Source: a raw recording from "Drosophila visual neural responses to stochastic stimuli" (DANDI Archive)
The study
The authors alter ion channel expression in single cell types of the fly's motion-detection circuit and ask how the timing of excitatory and inhibitory inputs sets the speed tuning of motion detection. Mi1 is a medulla neuron that excites T4, the direction-selective cell for moving light edges.

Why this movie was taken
It is one of many recordings collected to measure visual responses of single cell types with and without channel manipulation; this clip was not chosen for what it shows. A living female Drosophila overexpressing the potassium channel slowpoke in Mi1 (Mi1_GC6f_slo) is imaged in the optic lobe by two-photon microscopy (930 nm). The single grey panel is GCaMP6f fluorescence in Mi1, brighter when calcium rises. Visual stimuli were used in the session, but what was shown during this clip is not stored. Horizontal stripes or uniform flicker are probably stray stimulus light. The clip runs 0 to 59.69 s (195 frames, about 0.31 s apart), each averaging 4 raw frames, so faster changes are blurred; times assume 13 Hz (a series header says 3 Hz, taken to be an error). Frames appear already motion-corrected, which can leave black margins and jumps. Contrast is fixed; bleaching is uncorrected. Scale is not recorded; orientation may be rotated or mirrored.

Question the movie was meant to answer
Does calcium in these Mi1 neurons change over the clip, and if so where, when and how?

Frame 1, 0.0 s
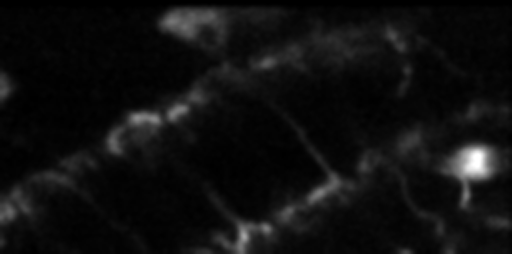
Mi1 neurons are columnar cells that carry light-increment signals down through the medulla, with roughly one cell per visual column. From other work, the lamina cell L1 releases glutamate that inhibits Mi1. Light silences L1, so Mi1 depolarizes, calcium enters, and its terminals in layers M9/10 release acetylcholine onto T4 dendrites. Relief from L1 is not the whole story: GABA receptors also shape Mi1's light response, and removing the glutamate receptor from Mi1 alone does not abolish it [PMC6845231]. Mi1 also arborizes in layers M1 and M5. Slowpoke is a calcium-activated potassium channel, so extra copies should strengthen repolarization and probably shorten or shrink Mi1's responses, shifting when excitation reaches T4. GCaMP6f reports the calcium that follows, not the voltage itself.

Here the Mi1 arbors form two roughly parallel bands, joined by thin axons that cross the dim neuropil between them. These are probably two of the Mi1 layers, though the frame alone cannot say which. The bands are patchy, as expected if the optical section cuts each column's arbor differently. One compact body with a short neurite far outshines the rest. It may be a soma with high resting calcium, strong indicator expression or poor health. The dimmer mass outside the upper band could be cell bodies.

A single frame cannot separate calcium from indicator amount, so this is only a starting level; activity must show as change within the same arbor.

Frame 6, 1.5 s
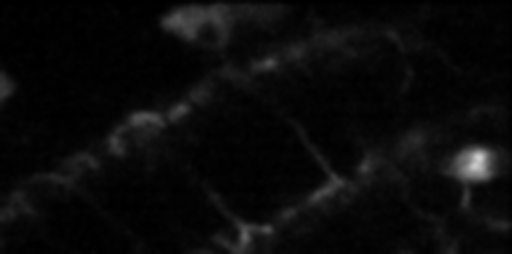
Mi1 calcium is probably falling in both bands at once. The first column's upper and lower arbors lose about 40% of their signal by 1.5 s, nearly all in the last two samples, and the next column's axon and lower arbor drop by about half from their 0.3 to 0.9 s peak. The very bright body and its neurite fade too, mainly after 0.6 s; the body starts at the display ceiling, so its true fall is larger than it looks. The mass outside the upper band loses about a third. If it is cell bodies, a smaller and slower change is expected there, because calcium enters and clears faster in thin neurites than in somata.

One possible cause is the end of a response to light that was on when the clip began. As light fell, L1 would release more glutamate and inhibit Mi1, and the extra slowpoke could help repolarize it. Bleaching or a little focus drift may contribute, but the arbors keep their shapes while they dim. Recovery in the same arbors would rule out bleaching alone.

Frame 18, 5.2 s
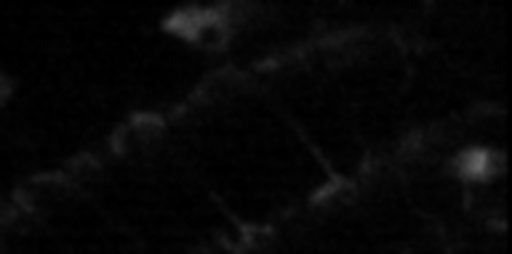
Individual Mi1 neurons are changing their calcium separately, column by column. One column's curved arbor in the upper band, its axon and its forked arbor in the lower band brighten at 2.2 and 3.4 s and dim at 2.8 and 4.0 s. The neighbouring column's upper arbor, axon and lower arbor do nearly the opposite, peaking at 2.5 to 2.8 s and at 4.0 s. The two ends of each column change together within one sample, so each set belongs to one cell, whose depolarization spreads through the whole neurite. Each column probably samples a different point in space, so local light changes could drive this alternation through L1; the stimulus is unknown.

By 4.6 to 5.2 s both columns are dim, apart from a small rise in the first at 4.9 s. The very bright body and its neurite, which had partly recovered at 2.5 s, also fade clearly. The outer mass changes less. The earlier idea of one shared decay is therefore too simple: recovery excludes bleaching alone, and opposite changes in neighbours make focus drift a poor sole explanation. Slowpoke's contribution cannot be judged without a control.

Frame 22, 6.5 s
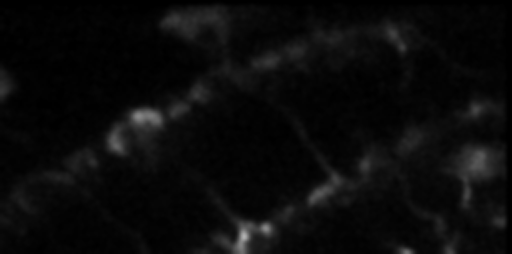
Many Mi1 neurons now raise their calcium almost together, where earlier the two neighbouring columns had alternated. Calcium stays low through 5.8 s, starts to recover weakly at 6.2 s in the first column and in an arbor where the upper band nears the very bright body, then jumps within one sample at 6.5 s. The first column's curved upper and forked lower arbors nearly triple, and the neighbour's arbors and axon rise more modestly. A third Mi1 joins: the far upper-band arbor and a lower-band patch beyond the very bright body roughly double together. Past the curved arbor, on the side away from the neighbour, the upper band barely changes, so the response is broad but not uniform.

A light increase covering many columns would explain this: L1 releases less glutamate and Mi1 depolarizes, probably increasing excitation to T4. The compact body at the tissue edge brightens in the same sample as the first column and may be its soma. The very bright body has stopped fading and is still near its minimum while its neurite brightens, as expected if calcium rises first in thin processes.

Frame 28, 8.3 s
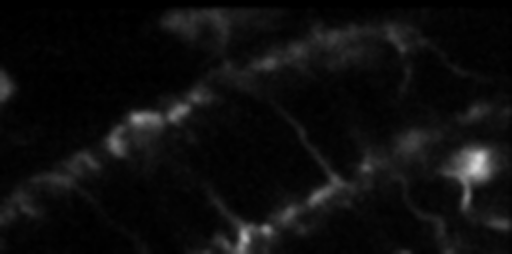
The broad calcium rise now separates by column. The neighbouring Mi1 lags the first: its upper arbor, axon and lower arbor double together at 6.8 to 7.1 s, then ebb by 8.3 s. The first column peaks at 6.8 s, dips by about a fifth at both ends at 7.4 to 7.7 s, and has recovered by 8.3 s. The third cell's far upper arbor and far lower patch peak at 6.8 s, sag at 7.4 s and recover by about 7.7 to 8.0 s. Staggered local light changes acting through L1 could produce this, with calcium clearance and potassium currents, including slowpoke, helping end each response.

The very bright body climbs slowly from about 6.8 s, then jumps at 8.3 s with its neurite, a side process, a lower-band patch and a thin process descending from the far upper band. The body keeps its shape while they all brighten, so calcium is probably rising through one branched cell that reaches both bands. If so, it is either a soma with unusual processes or a dense arbor of a cell that is not a simple columnar Mi1. The small arbor between the two columns also rises by 8.3 s, so the recruitment is not confined to this cell.

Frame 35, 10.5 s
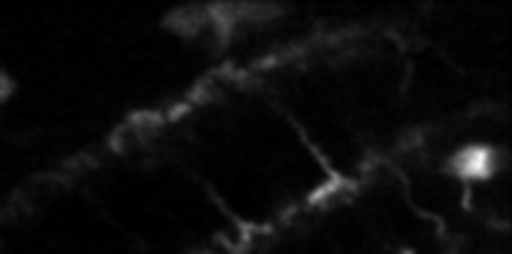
Calcium is shifting from the first Mi1 column to its neighbour, reversing their balance at 8.3 s. The neighbour's upper arbor, axon and lower arbor start rising at 8.6 s and double to a peak at 9.5 s, dip at 10.2 s and rise again at 10.5 s. The first column holds near its maximum at both ends until 9.5 s, then loses more than a third by 10.5 s. The third cell's far upper arbor drops earlier, at 9.5 s. Staggered changes that match at both ends of each cell again suggest separate column inputs, probably local light differences acting through L1, though intrinsic fluctuations remain possible.

The very bright body peaks at 8.9 s, then settles above its 8.3 s level while its attached neurite fluctuates lower. Slower calcium clearance in the larger compartment could explain this.

The stalk that joins the outer mass to the neighbour's upper arbor doubles with the neighbour at 9.5 s. It is therefore probably part of that cell, a neurite leading to a cell body in the mass, and its appearance reports calcium rather than focus. That would place the upper band on the cell-body side of the medulla, as expected for layer M1.

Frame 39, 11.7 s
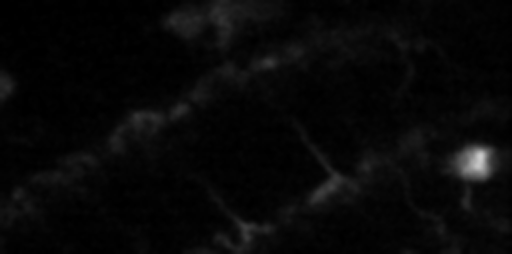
Mi1 calcium is falling in both columns again, in separate steps. The neighbour's lower arbor drops at 10.8 s, pauses near 11.1 s, then falls to about a third of its 10.5 s level by 11.7 s, with its axon, upper arbor and the stalk to the outer mass fading too. The first column, already declining, pauses from 10.5 to 11.1 s at about half its earlier level and then loses nearly half of what remains. So the fall becomes shared only in the last two samples, from 11.4 s.

Light decreasing across both columns could cause this: L1 would release more glutamate and hyperpolarize Mi1, calcium entry would stop, and clearance would take over, probably lowering excitation to T4. The extra slowpoke may hasten repolarization, but this cannot be tested here.

The shared step is wider than the two columns: the very bright body's side process, neurite and lower-band patch turn down at 11.4 s as well, with the body itself lagging. The edge body falls by half alongside the first column. The upper band beyond the first column holds steady, so uniform signal loss is unlikely.

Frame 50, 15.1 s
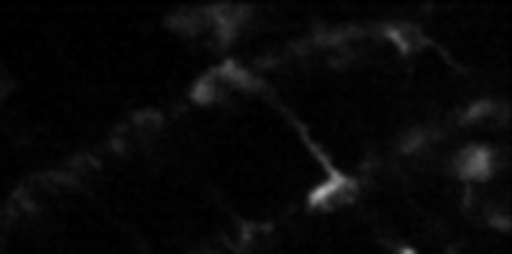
A subset of Mi1 neurons, led by the third cell and then the neighbour, fires up a strong calcium rise after about three seconds of quiet. Calcium ebbs in all the cells followed, to its lowest around 13.5 to 14.2 s. At 14.8 s the third cell's far upper arbor and far lower patch jump together from a quarter or less of their range to near maximum, with a thin axon visible between them. The neighbour has only begun to rise then; its lower arbor, axon and upper arbor reach their peak at 15.1 s. The first column does not change.

Such selectivity fits local light increments relieving L1 inhibition in some columns, though the stimulus is unknown and intrinsic activity remains possible. The stalk to the outer mass doubles with the neighbour while the rest of the mass stays flat. So does a spot beyond the lower band, joined to the neighbour's lower arbor by a faint continuation. The neighbour therefore probably runs from a cell body in the mass, through the upper and lower bands, and onward to a deeper layer. That suits M1 and M5 for the two bands, with the M9/10 terminals that excite T4 deeper still. The very bright body fades to its low level and does not join the jump.

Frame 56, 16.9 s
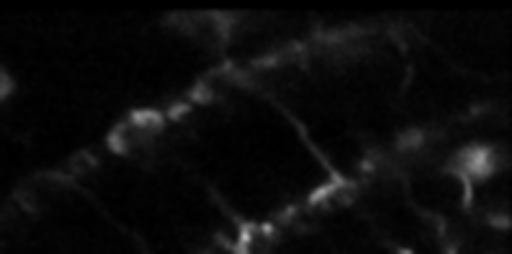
Calcium passes from the neighbour to the first Mi1 column, then rises in more cells, so activity again spreads in stages. The neighbour declines unevenly from 15.1 s, though its lower arbor and axon remain raised at 16.9 s; the third cell has fallen to about a third. The first column stays quiet until 16.0 s; its curved upper and forked lower arbors then rise together at 16.3 s and climb steeply by 16.6 s, with part of the axon between them emerging. The small upper-band arbor between the two columns follows mainly at 16.9 s, and the edge body rises after the first column, as it did at 6.5 s.

The very bright body, its neurite, its lower-band patch and the thin process descending from the far upper band also recover from 16.3 s. This broad recruitment begins about 9.8 s after the one at 6.5 s and involves many of the same cells, which hints at a repeating light stimulus under the separate column events. Successive light increments reaching different columns could produce the finer order through L1, but intrinsic activity is not excluded.

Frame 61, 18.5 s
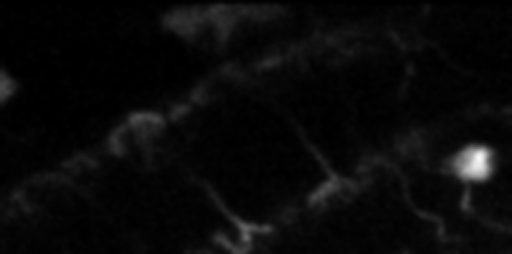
Mi1 calcium falls back in both columns, but in a staggered, graded way rather than the quick joint drop seen by 11.7 s. The neighbour's lower arbor and axon decline from 16.9 s with a brief rebound at 17.5 s, and the stalk to the outer mass fades with them. The first column's curved upper and forked lower arbors peak at 17.2 s, then dim steadily to just over half, while the small upper-band arbor between the columns stays raised until 18.2 s and drops by 18.5 s. Excitation is probably ending column by column as L1 inhibition returns, leaving calcium to be cleared.

The very bright body does the opposite, doubling steadily to 18.5 s. Its attached neurite rises only until 17.8 s and then falls back, so the body seems to accumulate and hold calcium longer than its thin process does. This suits a large compartment with slow clearance. The body keeps its shape as it brightens. The outer mass also brightens gradually, except for the stalk, which follows the neighbour down; this pattern fits slow calcium in cell bodies better than one shift of focus.

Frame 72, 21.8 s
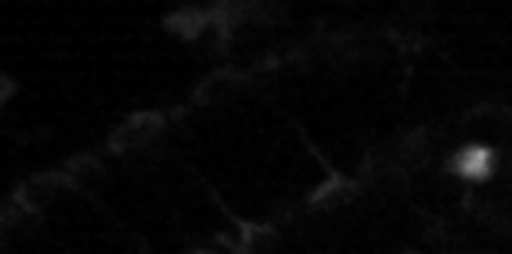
The two Mi1 columns fire together once more, then the whole population goes quiet. At 19.1 s the neighbour's arbors, axon and stalk make a brief peak, lasting about one sample. The first column's curved upper and forked lower arbors rise from 18.8 s, stay high until 20.0 s and fade by 20.6 s. A light increment shared by both columns but ending earlier for the neighbour could explain this through L1; intrinsic activity remains possible.

As the columns decline, the very bright body climbs to the display ceiling at 20.6 to 20.9 s with its neurite, side process, lower-band patch and the nearby winding process.

At 21.2 s all of these drop steeply. The thin processes fall to about half in one sample, while the body takes two to three, and by 21.8 s both columns are near their lowest too. So sharp a loss in the processes, with slower loss in the body and no change of shape, fits calcium entry stopping and the large compartment clearing more slowly. The step comes about 9.8 s after the shared fall that began at 11.4 s, which suggests that light switched off again across many columns.

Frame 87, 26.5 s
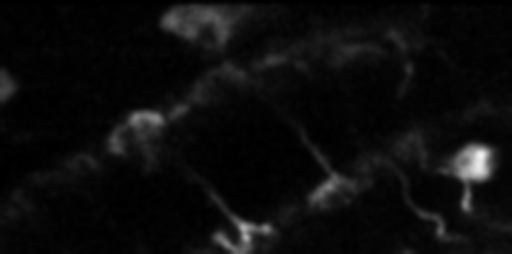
The neighbouring Mi1 now fires largely alone, then hands over to the first column. The third cell goes first: its far upper arbor and far lower patch flare together at 22.5 to 23.1 s while both columns are quiet. The neighbour's lower arbor, axon and upper arbor then jump at 24.3 s, peak at 24.9 s and stay high to 26.2 s, with the stalk and the spot beyond the lower band lighting up alongside. The first column stays silent until 25.8 s, reaches more than half its range at 26.2 s and nearly its maximum at 26.5 s, as the neighbour falls. Local light increments relieving L1 inhibition could produce this order.

The very bright body, faint until 25.8 s, more than doubles at 26.5 s with its neurite, side process and the winding process. The outer mass and edge body brighten in the same sample. The stalk stays raised but stands out less against the brightened mass. The first column's rise starts 9.8 s after the one at 16.3 s, itself 9.8 s after 6.5 s, so this is probably the next turn of a repeating population response, not a focus jump; the neighbour's simultaneous fall supports that.

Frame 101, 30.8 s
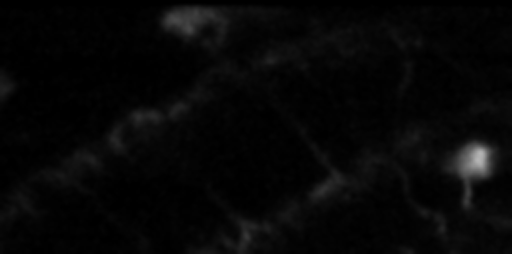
The two Mi1 columns share a peak, then fall out of step before both go quiet. The neighbour's upper and lower arbors are raised at 27.1 s, while the first column stays high. The neighbour has weakened by 27.7 s but rebounds at both ends at 28.3 to 28.6 s, and fades as the first column's curved upper and forked lower arbors recover sharply at 29.2 s. These matched changes again favour separate column inputs, perhaps local light acting through L1.

The very bright body is not simply slow. It and its neurite, side process, lower-band patch and the thin process descending from the far upper band make sharp joint peaks at 26.8, 28.3 and 30.2 s, the last while both columns are low. Changes this matched and this brief, in processes reaching both bands, indicate one cell firing with its own timing. By 30.8 s the processes have dropped to well under half and the body to about half, as other arbors reach low levels. This fall comes about 9.5 s after the one at 21.2 s, so it is probably the shared end of another light-driven response, with calcium clearing more slowly in the body, and not a general loss of signal.

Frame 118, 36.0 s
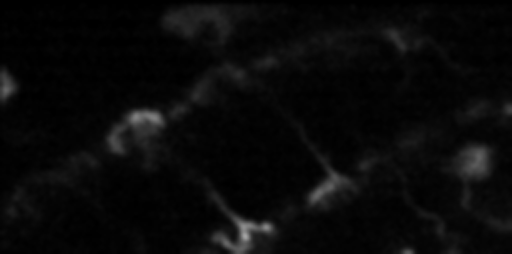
The Mi1 columns take turns again, then several become active. The neighbour's upper arbor, axon and lower arbor rise at 31.4 s and peak at 31.7 s. By 32.6 s they have dimmed while the first column makes a brief, modest rise. The neighbour fires again, strongly and alone of the two, at 33.8 to 34.2 s, with its stalk and the spot beyond the lower band. Both are low at 35.1 s. The first column then surges at 35.4 s and is near its maximum by 35.7 s, followed by a smaller rise in the neighbour at 36.0 s. Local light increments relieving L1 inhibition at different times probably drive this, though intrinsic activity remains possible.

The third Mi1 keeps its own timing: its far upper arbor and far lower patch brighten at 31.7 to 32.0 s, reach a maximum at 32.9 s while both other columns are lower, and rise again at 33.8 to 34.5 s. A thin process leads from the upper arbor toward the patch, supporting one cell.

The very bright body stays low throughout, so these are single-column events within a quiet phase of the wider population. The edge body rises with the first column at 35.4 to 36.0 s, as it has before, which fits its soma better than movement.

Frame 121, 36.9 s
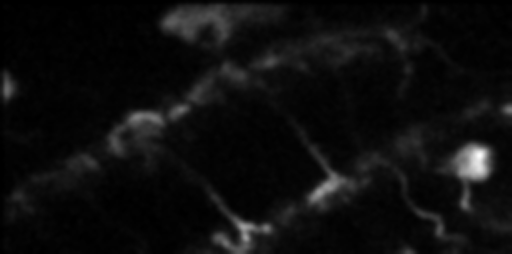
Mi1 calcium now rises across much of the population, on top of separate column timing. The neighbour's lower arbor, axon and upper arbor nearly double at 36.3 s, dip at 36.6 s and recover at 36.9 s, with the stalk following. The first column's curved upper and forked lower arbors dip by little more than a tenth and recover, so it stays active throughout. A light increment reaching the neighbour slightly later could do this by relieving L1 inhibition. The small upper-band arbor between the columns also brightens at 36.3 s and remains raised.

The very bright body triples between 36.0 and 36.9 s, climbing at every step. Its neurite and the thin process descending from the far upper band rise with it, as does the winding process, which gets there first. The body keeps its shape, and these are the same processes that brightened with it from 16.3 and 26.5 s, so rising calcium in one branched cell explains the change better than a new focal plane. The outer mass brightens more slowly, as cell bodies might. This recruitment begins about 10 s after the one at 26.2 to 26.5 s, in keeping with a repeating stimulus.

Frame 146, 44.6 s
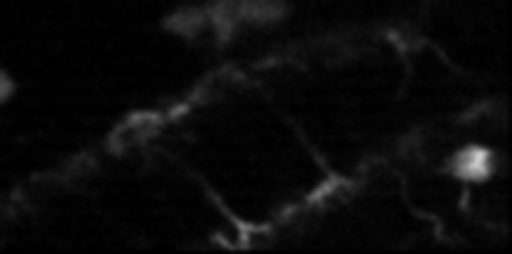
A further Mi1 cell joins in, on the far side of the first column from the neighbour. Its upper-band arbor climbs to a peak at 39.4 to 39.7 s, stays raised to 40.9 s, with a thin axon running inward from it, and fades by 42.2 s. The neighbour does the reverse: it is weak from 38.5 s, then rises at both ends from 41.5 s, peaks at 42.5 s and falls to half by 44.6 s. The stalk follows it closely. The first column stays high throughout until 43.7 s, its longest active spell so far, before it too declines. Local light increments relieving L1 inhibition at different times could produce this order, though intrinsic activity remains possible.

The very bright body reaches the display ceiling from 37.8 to 41.2 s, hiding its true peak, then declines in uneven steps. Its neurite and side process begin falling at 41.2 s and are down to about half by 42.2 s. That cell is therefore quieting while the first column and neighbour are at their strongest, so the two trends are separate: neither one focus shift nor general signal loss would dim one and brighten the others. The first column, neighbour and small arbor between them come down together from about 44 s, probably as excitation ends and calcium clears.

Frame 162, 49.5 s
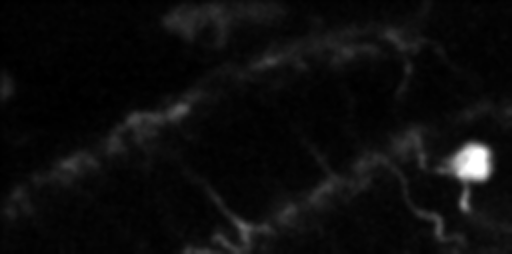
The Mi1 population goes quiet, rises broadly, then partly fades as the very bright body surges. Both columns are near their lowest at 45.8 s, with the third cell and edge body low as well. The small arbor between the columns stirs first, at 46.2 s. At 46.5 s the first column, the neighbour and the third cell begin rising together, and the first column peaks at 46.8 s, three times its 45.8 s level. This comes about 10 s after the previous broad rise, so a repeated light increment relieving L1 inhibition across columns is a likely cause. The edge body rises with the first column.

The columns then separate. The first falls to about half by 47.7 to 48.0 s and fires a second time at 48.6 to 48.9 s, at both ends. The third cell holds its level to 48.0 s. The neighbour weakens from 48.0 s and is low by 49.5 s.

The very bright body nearly triples and reaches the display ceiling at 49.5 s. Its side process and the kinked process from the lower-band patch beside it rise and fall in step and nearly meet, so they probably form one branch of the same cell. The body keeps its shape, so rising calcium in that cell is the simplest reading.

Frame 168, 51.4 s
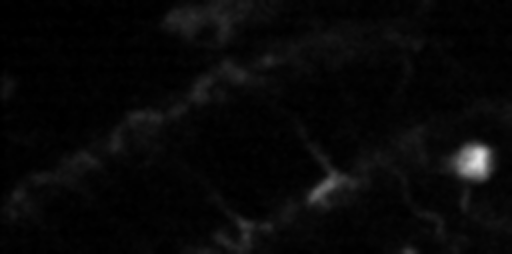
The neighbouring Mi1 shows a modest recovery as the first column quiets, and then the wider population switches off. The neighbour's lower arbor and axon start rising at 50.2 s, its upper arbor joins by 50.5 s, and after a dip at 51.1 s the lower arbor reaches about half its range at 51.4 s. The spot beyond the lower band rises with it, as expected for a deeper part of the same cell. The first column's forked lower arbor and curved upper arbor weaken unevenly from 49.8 s. A light increment reaching only the neighbour's column could relieve its L1 inhibition while calcium clears next door, though intrinsic activity remains possible.

The very bright body fluctuates near the display ceiling and peaks at 50.8 s with its neurite, side process and kinked process. The processes then lose about half their signal in one sample, by 51.1 s, while the body holds and drops by about a third only at 51.4 s. A loss that starts in thin processes and reaches the large compartment a sample later fits calcium entry ending and clearing at different rates; a focus shift should hit them together. The drop also comes about 10 s after this cell's decline at 41.2 to 41.5 s, as if a repeating light step had ended.

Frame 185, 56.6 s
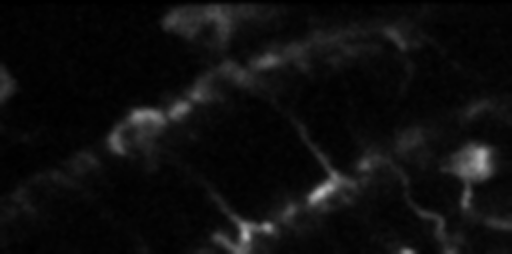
The neighbouring Mi1 fires one brief, isolated response, then many Mi1 cells rise together. After a small flicker in both at 51.7 s, the columns are quiet by 52.3 s and stay low to 54.5 s. At 54.8 s the neighbour's upper arbor, axon and lower arbor light up as one cell, with the stalk to the outer mass and the spot beyond the lower band, while the first column stays dim. By 55.7 s they have largely faded, so the whole event lasts under a second. At 56.6 s the first column's curved upper and forked lower arbors more than triple, with the neighbour, the small arbor between the columns and the third cell. A local light increment followed by a broader one, relieving L1 inhibition, could explain this order. The broad rise comes about 10 s after the one at 46.5 s.

The very bright body declines gradually to its minimum at 55.7 s without changing outline, compatible with slow calcium clearance. The winding process flashes at 55.4 and 56.0 s while the body stays low, so it probably belongs to a different cell. At 56.6 s the body and its neurite recover, and the edge body triples with the first column, as it has at earlier rises. The outer mass also more than doubles, so a small movement may add, but the arbors themselves keep their shapes.

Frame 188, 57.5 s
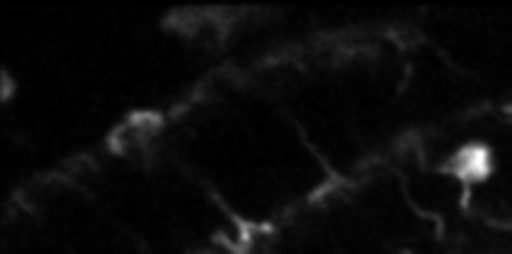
The neighbouring Mi1 and the small upper-band arbor between the columns drop out of the shared response, while the first column sustains it. The neighbour's lower arbor and axon stay high until 56.9 s, then halve by 57.2 s, and the stalk fades with them. The small arbor declines from 56.9 s. The third cell's far upper arbor and far lower patch peak at 56.9 s and then halve by 57.5 s. The first column's curved upper and forked lower arbors dip slightly at 57.2 s and recover fully. A light increment ending sooner for some columns could let L1 inhibition return there first, with calcium clearance following, though intrinsic activity remains possible.

The very bright body barely changes to 56.9 s, then nearly doubles by 57.5 s, with its brightest part touching the display ceiling. Its side process, the kinked process it nearly meets and the thin process descending from the far upper band rise in step. This is the same set that rose within about a second of each earlier broad response, so a branched cell that responds later than the columns, and whose large compartment fills slowly, explains it well. The outer mass loses its stalk because the neighbour has gone quiet, which is no sign of movement.

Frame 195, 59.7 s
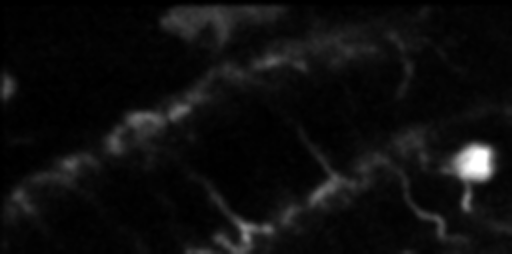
Mi1 activity spreads outward again as the clip ends: the neighbour and several upper-band arbors regain calcium while the first column stays high. The neighbour's lower arbor, weakest at 57.8 s, recovers with its axon from 58.2 s, peaks at 59.4 s and then eases, and the stalk to the outer mass returns with it. The first column's curved upper and forked lower arbors hold near their maximum through 59.4 s and ease only in the last sample. By 58.8 to 59.1 s the small arbor between the columns and upper-band patches on either side of the pair have roughly doubled. The third cell declines meanwhile. Light increments reaching different columns in turn could relieve L1 inhibition this way, though intrinsic activity remains possible.

The very bright body dips slightly until 57.8 s, then climbs to the display ceiling at 58.8 to 59.7 s with its side process, kinked process and the thin process descending from the far upper band. Its cell is therefore active again about 2 to 3 s after the broad rise at 56.6 s, the same order seen from 46.5 to 49.5 s. Slowpoke's effect on timing still needs a control recorded with the same known stimulus.

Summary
Mi1 neurons carry light-increment signals down single visual columns to T4. From other work, light silences L1, which relieves glutamatergic inhibition of Mi1; GABA receptors also contribute [PMC6845231]. Calcium then enters and acetylcholine release excites T4. Here calcium rose and fell on two time scales. A slow population cycle recruited the first column, the small arbor beside it and the very bright body's cell about every 10 s, with first-column rises starting near 6.5, 16.3, 26.2, 35.4, 46.5 and 56.4 s. The very bright body's cell was active for about 5 s of each cycle and fell near 11, 21, 31, 41 and 51 s. On top of this, single columns fired alone for one or two seconds: the neighbour at 15.1, 24.9, 33.8 and 54.8 s, a third cell at 22.8 and 32.9 s. Each cell's upper and lower arbors changed together, as expected if depolarization spreads through the neurite. The neighbour could be followed from a stalk in the outer mass to a spot beyond the lower band, so the bands are probably M1 and M5, with the M9/10 output mostly out of view. Slowpoke's contribution cannot be isolated here.

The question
The movie answers it: calcium changes strongly in the Mi1 arbors and axons of both bands, several-fold and repeatedly, both across the population about every 10 s and column by column. Neither bleaching nor uniform signal loss explains this, because the neighbour and the third cell each fire while other columns are silent. Registered image shifts were small and structures kept their shapes, so movement is a minor contributor. The outer mass changes outline mainly because its parts brighten separately: the stalk follows the neighbour, and the edge body follows the first column. The cause of the cycle is not recorded. A control fly shows a similar cycle of about 10.1 s, half on and half off, and Mi1 is known to respond to 5 s full-field flashes [PMC6845231], so a repeating light stimulus is likely. Stimulus timing, true onset speed and slowpoke's effect remain unanswered; the 0.31 s averaging blurs onsets, and the very bright body is clipped at its peaks.

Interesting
First, the population follows a 10 s cycle but the neighbour and third cell do so weakly, often firing in the quiet half. I am confident of the cycle, moderately confident it is stimulus-driven. Their receptive fields may lie over other parts of the stimulus, or their activity may be intrinsic. Record in darkness and with mapped local flashes.

Second, neighbouring columns are independent more than antagonistic. They sometimes alternate (2.2 to 4.0 s), but over the clip their calcium is positively correlated (about 0.5), and only about a third of their large joint steps go in opposite directions. Lateral inhibition is therefore not required. Test it with paired flashes at one- and two-column separation.

Third, the very bright body responds about a second after the first column and clears more slowly than its own thin processes, which halve in about one sample while the body takes two to three. It could be a soma or dense arbor of a branched cell reaching both bands, perhaps not a typical Mi1, or an unhealthy cell. Confidence in the slow clearance is good, in the identity low. Image volumes with a calcium-insensitive marker, trace its processes, and compare decay in slowpoke and control flies.

